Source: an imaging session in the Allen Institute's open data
# A motor cortex neuron that was busier at rest than when it earned water

For sixteen minutes, one excitatory neuron in a mouse's motor cortex controlled a water spout. Its bursts of activity brought the spout within reach on 53 of 75 trials. That looks like a cell that has been driven up by reward. Yet a few minutes earlier, with nothing at stake, the same neuron had been twice as active, and its resting activity would have won water about as often.

What distinguished the task was when the cell stopped. It almost never burst in the seconds after a reward, while a different set of cells took over. Its bursts usually began together with those of one very active partner cell, as they already had at rest. And the clearest changes over the session appeared in cells that had no control over the spout, during the seconds when the mouse was drinking.

## The circuit and the task

The cells lay 125 µm deep in primary motor cortex, a depth that corresponds to upper layer 2/3. Pyramidal neurons in this layer excite one another, share local inhibition, and feed the deeper layers that carry motor commands out of the cortex. In this nine-month-old male mouse, excitatory neurons made the slow calcium indicator GCaMP6s. Twenty hand-picked cells were followed by two-photon imaging at 19 frames per second, through four minutes of rest (where about two frames in five are missing) and then the task.

Each trial began with a tone and the spout withdrawn. Whenever one chosen cell, the conditioned neuron, brightened past a fixed threshold, the spout stepped toward the mouse, faster for brighter signals. Nine steps within ten seconds brought it into reach, and a lick then released water. Steps followed the neuron's fluorescence within about a tenth of a second throughout the session.

Other work with this task found that mice raise the conditioned neuron's activity within minutes, about 2.2-fold by the fortieth trial, while most surrounding cells change little (Daie and colleagues, bioRxiv 2026, PMC12991118). A new neuron is normally chosen each day, from cells that are active but respond only weakly when a trial starts. How much practice this mouse had is unknown.

Below, activity is given as a percentage above each cell's baseline brightness. A burst is a distinct calcium transient reaching at least 80% above baseline, and probably reflects several spikes. All twenty cells also carried a shared background glow, presumably from the surrounding mesh of axons and dendrites. Bursts and correlations refer to what a cell did beyond that glow.

## 1. The conditioned neuron was more active at rest

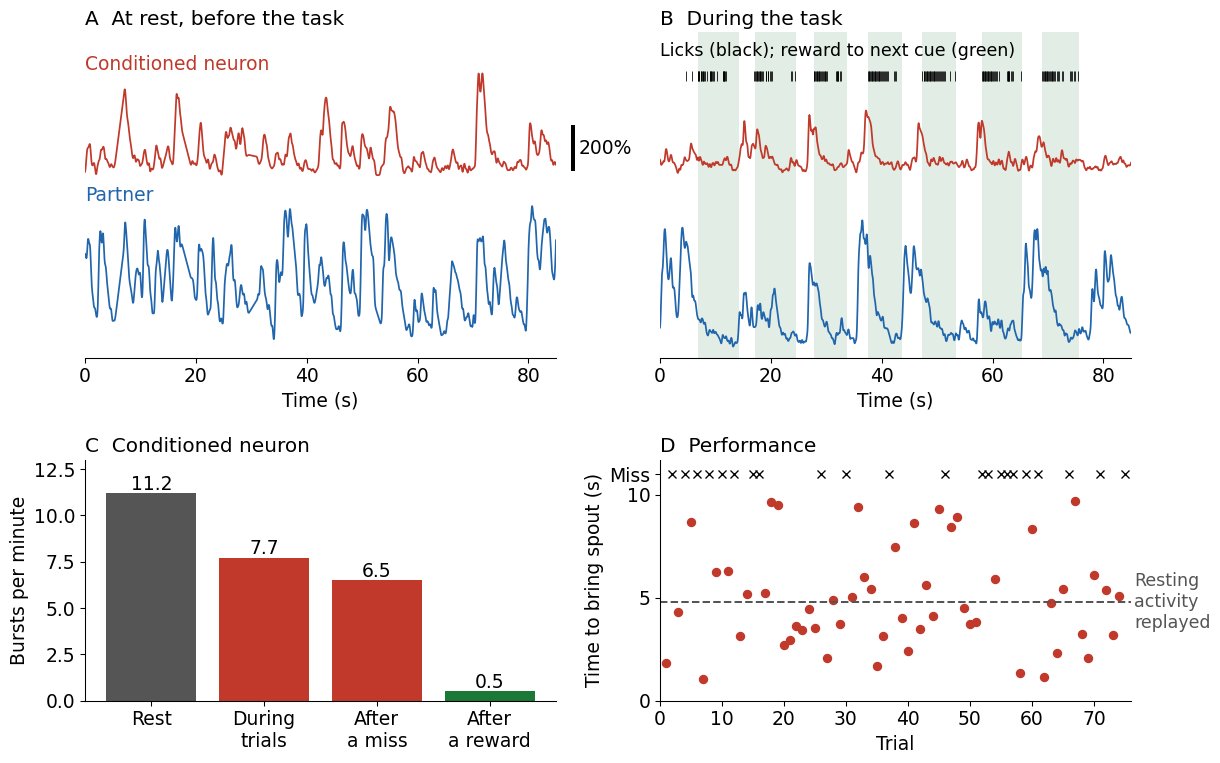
At rest the conditioned neuron burst 11.2 times per minute (panel C), in busy stretches like that in panel A, broken by silences of up to 35 s. Over the whole task it burst 4.9 times per minute, and during the trials themselves 7.7, a smaller and less certain difference. Its typical burst shrank from about 200% to 150%. Its mean activity, glow included, halved from 79% to 38%, and no four-minute stretch of the task averaged more than 45%.

The resting activity was enough to solve the task. A model of the spout, with one fitted gain, reproduced the outcome of 74 of the 75 real trials. Fed the resting activity, it succeeded on 73% of imaginary trials (plausibly 50% to 90%, given so short a rest), against the mouse's real 71%. The median time to arrival, counting misses as slowest, was 4.8 s for resting activity (dashed line in panel D) and 5.9 s in the real task. This is partly by design, since the threshold had been set close to the cell's median brightness at rest.

The cell had not simply faded, since its baseline brightness differed by only about 2% between the two periods. The field as a whole had not gone quiet either: the shared glow was similar during trials and higher during drinking. Nor had the cell been picked for a lucky spell, because it was already chosen about 80 s into the rest period and kept the same 11.2 bursts per minute afterwards. The usual preference for active cells with weak trial responses would favour a cell like this one, however, so it need not be typical of its neighbours.

The likeliest reading is that the neuron fires best in some state that was common at rest and that the task kept interrupting. Motor cortex contains such cells. In deep layers, one group of output neurons fires less during movement, largely because the fluctuations in its membrane potential shrink (Cell Reports 2015, PMC4451462). Whether that mechanism applies here is a guess, and the mouse's body movements were not available to check.

## 2. In a good run of trials, the neuron only matched its resting rate

The first half of the session resembled the published learning curve. The mouse succeeded on 5 of the first 10 trials and on 17 of trials 21 to 40. Between those stretches, the neuron's rate during trials rose from 5.0 to 11.6 bursts per minute. That is a doubling, but it only matched the resting rate, and the cell's mean activity in those trials was still little more than half its resting value.

A slump followed, and then a recovery (panel D above). In trials 52 to 61 the mouse succeeded only 3 times and the rate fell to 2.8 bursts per minute. In the last 14 trials it succeeded 11 times, at 8.4 bursts per minute. Three consecutive misses in the slump coincided with a shift in focus of about 3 µm, so part of it may be optical. Either swing in success could be chance (p = 0.08 for the early rise, 0.16 for a slump this deep), and across all 75 trials the neuron's activity showed no trend (rank correlation 0.05).

The timing of the bursts did help a little. Slid to random positions relative to the trials, the same activity would have succeeded 67% of the time, which is within chance of the real rate, but the spout would have arrived about 1.5 s later. Much of that advantage is expected from the silence described next.

The mouse did become quicker at collecting water. The typical delay from the spout's arrival to the rewarded lick fell from 0.21 s over the first 18 rewards to 0.07 s over the last 18. The animal was therefore attending to the spout, even though the neuron gave no firm evidence for or against conditioning.

## 3. The neuron fell silent after reward

From half a second after each reward until the next tone, typically about seven seconds after the reward, the conditioned neuron almost never began a burst. It produced 3 in a total of 335 s. Randomly shifted timing predicts 27, and none of 2,000 shifts gave fewer than 16.

The pause between trials was not enough to cause this. After a miss the neuron carried on at 6.5 bursts per minute, against 0.5 after a reward (panel C above). Nor was the cell exhausted. Only 1 of its 44 bursts around the time of a reward was followed by another within 1.5 to 6 s. The same happened after 11 of 35 unrewarded bursts, and after 36 of the 44 bursts at rest, which were at least as large.

Something about drinking, whether the water or the movements that go with it, appears to inhibit this cell or remove its drive. Recruitment of local inhibitory neurons by the cells that become active during drinking is one plausible mechanism. The task may also favour silence, because the next trial waits for the neuron to be quiet for half a second, but the silence was there from the first rewards.

One curiosity fits a suppression that at first lingered into the next trial. The first 13 trials alternated perfectly between success and failure. The pattern then broke, and over the whole session the difference was within chance: 66% success after a reward and 81% after a miss.

## 4. The neuron burst with a partner it already had

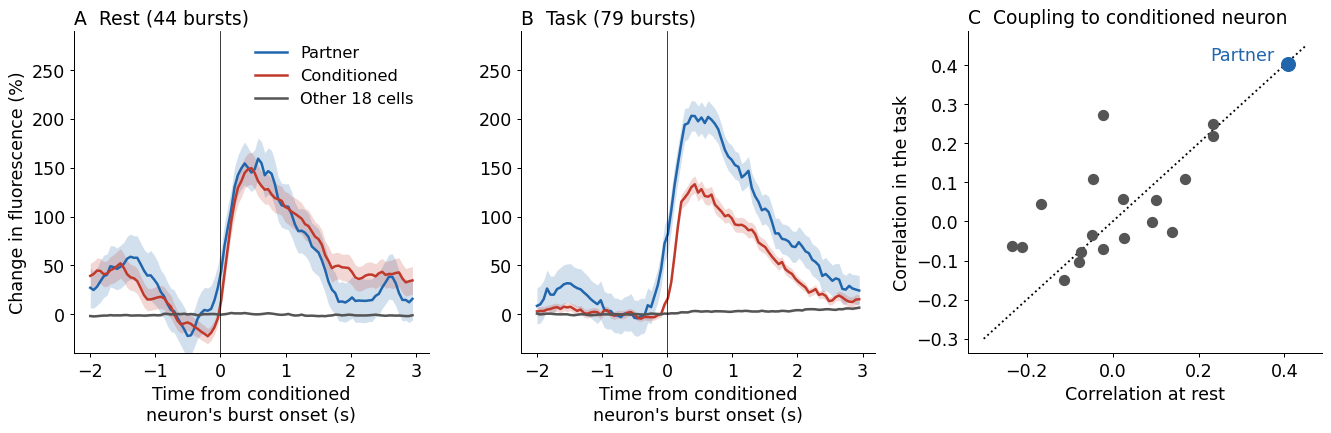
Most of the other cells were sparse, with a median of less than one burst per minute. One was exceptional. This partner produced large bursts, typically over 400%, about 18 times per minute at rest and 14 times per minute in the task.

In the task, 67% of the conditioned neuron's bursts began within half a second of the start of a partner burst, where chance gives 23%. At rest the figures were 70% and 27%. The two cells rose together, while the average of the other eighteen stayed flat (panels A and B). Neither consistently led: whichever cell marks time zero, the other seems to start slightly earlier. Only two other cells rose reliably before the spout arrived, and both did so weakly.

The pairing predated the task and was not strengthened by it. The correlation between the two cells was 0.41 at rest and 0.40 in the task. More broadly, cells that tended to follow the conditioned neuron at rest also did so in the task (panel C; correlation of 0.73 across the 19 cells, or 0.61 without the partner).

The two are not one cell seen twice. Their frame-to-frame noise was unrelated, and the partner often burst alone. Allowing for measured brain motion barely changed their correlation.

The relationship was lopsided. Only 23% of the partner's bursts in the task were joined by the conditioned neuron, down from 46% at rest. The partner also burst just as often on failed trials as on successful ones, 19.1 against 18.6 times per minute. Misses were therefore not periods when this little circuit was idle. They were periods when the conditioned neuron seldom joined in, following 10% of the partner's bursts against 44% on successful trials. A joint burst was neither necessary nor sufficient, though: one occurred in 37 of the 53 successes and in 6 of the 22 misses.

A simple explanation is a shared, pulsing input that readily fires the partner and only sometimes carries the conditioned neuron over threshold. The task would then have lowered the conditioned neuron's readiness to follow more than it reduced the input. A direct connection between the two cells is also possible, since calcium signals are too slow to tell these arrangements apart.

## 5. Drinking recruited other cells, in two waves

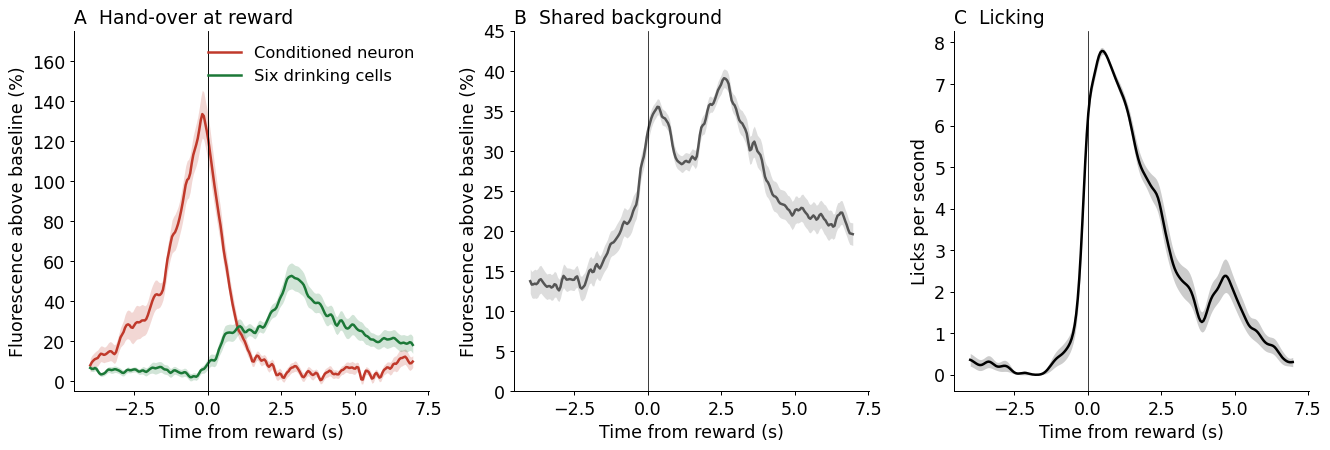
As the conditioned neuron's signal decayed, six other cells came on (panel A). Of their 160 bursts, 76% began between half a second before a reward and six seconds after it, a window covering 36% of the session. Cells picked as responsive on alternate rewards also responded on the remaining ones. Each was unreliable, bursting on between a sixth and about half of the rewards, so successive drinks were accompanied by different combinations of cells.

The shared glow rose too, with two peaks (panel B). From 13% before the reward it reached 35% at 0.3 s, dipped, and reached 39% at 2.6 s. The second rise appeared on 41 of 53 rewards. Two of the six cells belonged mainly to this late wave, with bursts typically starting 2.4 and 3.0 s after the reward. The task had a slot for light stimulation 2.25 s after reward, but none was logged and the wave began half a second earlier.

The late wave does not track the amount of licking, which had by then fallen from 7.4 to 3.4 licks per second (panel C). It began at about the same time in short and long bouts of licking, though it lasted longer in long ones. It could accompany swallowing, the drop running out, or a change of posture. These remain guesses. Water was not strictly needed to raise the glow, which also rose in 9 of 12 bouts of unrewarded licking.

The next tone and the withdrawal of the spout ended what remained of this state. On trials following a reward, the glow fell by 10 percentage points within two seconds, and the partner rose by 60 points within the first 0.7 s. After a miss, when the glow was already low, the same tone barely changed it. The conditioned neuron's own rise at the tone was small, about 13 points after rewards.

Drinking also moved the brain, by less than a micrometre on average. Removing everything that this motion could predict halved both the glow's response and that of the six cells, though both remained clear. The correction is harsh, because real activity and motion share a cause, but the size of the drinking response is uncertain.

## 6. The response to drinking changed partway through

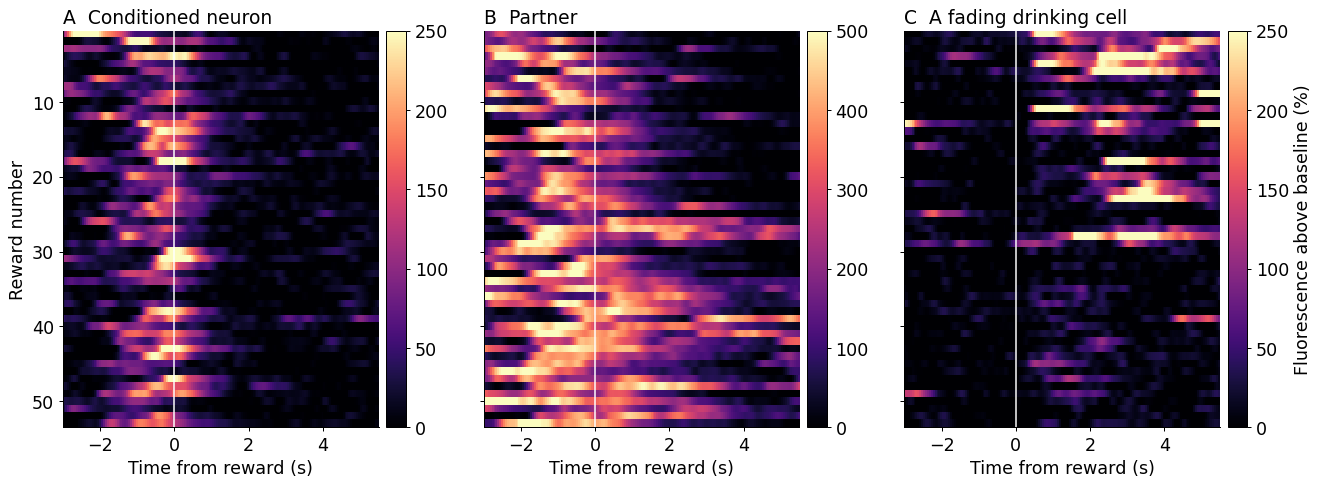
Each row here is one reward. The conditioned neuron looks much the same from top to bottom (panel A). The partner does not (panel B). Early in the session it shut down after reward along with the conditioned neuron. From about the 26th reward, some eight minutes in, it often stayed active while the mouse drank. Its activity one to five seconds after reward grew from 34% over the first 18 rewards to 160% over the last 18.

Two drinking cells went the other way. One fell from 87% to 14% (panel C), and the other from 35% to 4%. All three trends exceeded every one of 400 comparisons with shifted timing. Meanwhile the conditioned neuron stayed at 8% in this window, and the shared glow stayed at 31%. Similar overall activity was thus accompanied by a different mix of active cells.

The partner's change is hard to blame on the optics. Its baseline and peak brightness held to about 1%, and its activity just before the spout arrived showed no significant trend. The two fading cells are less secure, because both also grew quieter outside drinking and the image drifted sideways by about 2 µm over the session.

Lick bouts shortened over the same period, from 3.0 to 2.1 s, which suggests waning thirst or a more practised way of drinking. Bout length did not explain the three cells' activity once time in the session was allowed for, however. A slow change in motivation or posture is the simplest guess, with local plasticity another possibility. Whatever released the partner did little to release the conditioned neuron, which joined only 1 of the partner's 25 bursts after rewards, against a quarter at other times. Their silences after reward are therefore unlikely to depend solely on one shared input.

## 7. Drinking was visible almost everywhere, spout control in few cells

The two halves of a trial were represented very differently. A readout can be scored on held-out stretches of the session, with 0.5 meaning chance and 1 meaning perfect separation.

For telling drinking from the trial period, one typical sparse cell scored 0.80, five scored 0.88, and all eighteen scored 0.94. Most of what a single cell offered was the shared glow. Without it, one typical cell was near chance, five scored 0.77, and eighteen scored 0.89. Distinct bursts alone scored about 0.75, all of it from the six drinking cells, which filled one another's gaps: at least one of them burst on 51 of the 53 rewards. Brain motion alone scored 0.93, so these scores mark a bodily state and do not establish a code for reward.

For detecting moments when the spout was advancing quickly, the conditioned neuron scored 0.98, as it must. The partner alone scored 0.75, and all nineteen other cells together reached only 0.80. Brain motion, sampled only about once a second, scored 0.53, and the glow rose by just 9 points during the conditioned neuron's bursts. The bursts that earned water are thus unlikely to have been a movement artefact or a surge of the whole field. They belonged to a small group, and much of their variation was not shared with any other recorded cell.

## 8. A rare trio came on while the pair was quiet

Three otherwise sparse cells occasionally came on together for seconds at a time. They did so for about 17 s at rest, mostly in one 14 s episode, and for about 15 s in the task, spread over four episodes. Their pairwise correlations were 0.76 to 0.87 at rest and 0.44 to 0.56 in the task.

During these episodes the conditioned neuron stayed near baseline, as it did for about half of the task anyway, and the partner ran at less than half its usual level. The surrounding tissue was not quiet, for the glow rose, nearly doubling in the episodes at rest. Three of the four task episodes fell in missed trials, two of them at the start of the slump. So few events support only a suggestion: an occasional behaviour, perhaps grooming or a shift of posture, may engage its own group of cells and displace the conditioned neuron and its partner.

## What this session suggests

In this one mouse, the task drew on a pattern that the cortex already produced. A pair of cells burst together at rest and went on doing so during trials. When water arrived, the conditioned neuron gave way to other cells, as did its partner early in the session. Success usually came when the less active member joined one of its partner's bursts in time.

This does not contradict the learning seen across many mice, and twenty selected cells over sixteen minutes cannot speak for the whole layer. It does show why the starting point matters. Measured against its first ten trials, this neuron doubled its burst rate during trials by mid-session. Measured against rest, it had at best recovered what it lost when the task began.

